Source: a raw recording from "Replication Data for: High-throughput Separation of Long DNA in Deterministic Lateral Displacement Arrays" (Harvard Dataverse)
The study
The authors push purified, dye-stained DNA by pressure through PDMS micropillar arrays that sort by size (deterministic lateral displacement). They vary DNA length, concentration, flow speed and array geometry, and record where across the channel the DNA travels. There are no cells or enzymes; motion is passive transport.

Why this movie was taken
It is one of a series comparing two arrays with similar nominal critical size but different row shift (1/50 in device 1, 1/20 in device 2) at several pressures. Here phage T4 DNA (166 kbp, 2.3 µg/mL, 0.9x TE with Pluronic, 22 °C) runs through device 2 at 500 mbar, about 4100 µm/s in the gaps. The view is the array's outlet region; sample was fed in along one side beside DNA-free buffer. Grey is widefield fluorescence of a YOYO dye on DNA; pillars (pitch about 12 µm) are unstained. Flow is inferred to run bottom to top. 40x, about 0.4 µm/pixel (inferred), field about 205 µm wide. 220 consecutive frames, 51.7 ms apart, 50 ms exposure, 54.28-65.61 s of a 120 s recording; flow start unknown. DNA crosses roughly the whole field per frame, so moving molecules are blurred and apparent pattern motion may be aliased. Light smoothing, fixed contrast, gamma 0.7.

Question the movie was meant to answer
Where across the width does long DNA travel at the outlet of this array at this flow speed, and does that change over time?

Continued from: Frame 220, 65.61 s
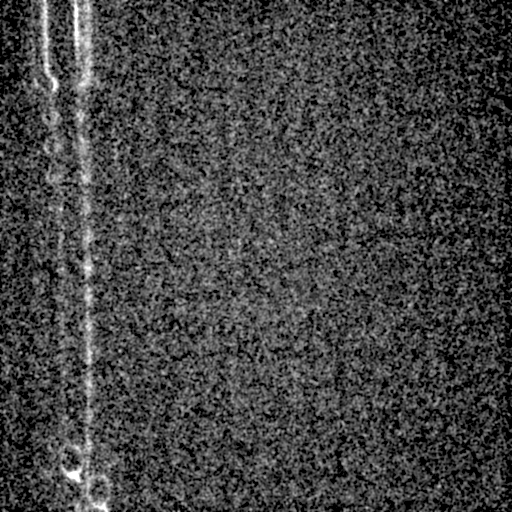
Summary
Pressure carries T4 DNA, long flexible coils, through an array of pillars. In deterministic lateral displacement generally, a particle's effective size decides whether it follows the tilted rows or zigzags; shear stretching makes that size uncertain for DNA. Only the last few upstream rows in view still shift sideways; the final 11 line up and lead into divided outlet channels. Throughout 54.28-65.61 s, the DNA kept to a few neighbouring rows near one side. A persistent main stream fed two close lines in one outlet channel, while a row nearer the side came and went. From 54.38 s on, DNA repeatedly entered a row farther out, usually for one exposure (57.54, 58.21, 62.87, 65.19 s), but that row opens into the main exit channel. The load fluctuated strongly: dense pulses ran through at 58.68, 59.25, 59.45, 59.71 and 63.69 s, with near-drained intervals such as 58.88, 61.31 and 62.82 s. DNA repeatedly draped the upstream pillars, mostly for one exposure but at one site for 11 (64.16-64.68 s). When inner pillars were most heavily draped, the side lane's exit about 50 ms later averaged roughly twice its usual brightness. Transient hooking plus uneven supply probably explains the switching, but blur hides individual molecules and neither cause is proven.

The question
At the outlet, T4 DNA travels in a narrow band near one side, with lanes about 18, 30 and 36 µm from that edge of the field and a weak one at 13 µm; no distinct stream appears elsewhere. The band holds from 54.28 to 65.61 s without drift, but its lane loads change from frame to frame (compare 58.21, 58.88, 62.82 and 65.61 s). The movie answers location and stability clearly for these 11 s, but the sorting question only partly. DNA staying beside the same columns says little here, because those rows are not shifted. In the matching 10 mbar movie, aligned on the same pillars, most exit signal lies about 32-64 µm from that edge, against 17-35 µm here. The rows shift away from the hugged side, so if sample enters there, faster flow displaces T4 DNA less, as expected if stretching reduces its effective size. The inlet position and the rest of the recording are needed to confirm this.

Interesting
1. DNA draped pillars in the upstream part of the view (58.16, 58.88, 65.61 s), essentially only where rows still shift, and draping there did not stand out at 10 mbar. This could be hooking of stretched coils, or DNA crossing behind a pillar to the next row as the lattice shifts. The step from inner draping to the side lane is fairly sure; the outer-row counterpart is weaker, though clear at 64.73-64.78 s. Millisecond or strobed imaging of sparsely labelled DNA, with shorter DNA as a control, would show whether coils truly stop there.

2. DNA arrived in irregular pulses, sometimes after pillars had been draped (58.16-58.21, 59.40-59.45 s). Molecules may clump, or supply may fluctuate. Elastic DNA waves are known in pillar arrays, but at 400 µg/mL, about four times overlap, for lambda DNA (PMC10893274); this sample is at 2.3 µg/mL, so the same mechanism is uncertain. Simultaneous inlet and outlet imaging across a dilution series would separate these.

3. DNA left in discrete lines set by the pillar flank it followed and by dividers that each collect two columns, so the outer row merges with the main exit (58.21, 62.87 s) and the outlet profile hides row changes. The outer main line never emptied, while the inner one switched between nearly dark and intense with the pulses. Fairly sure of the merging; the link to DNA density has exceptions (65.25 s). Rigid beads and measurements several rows upstream would test this.

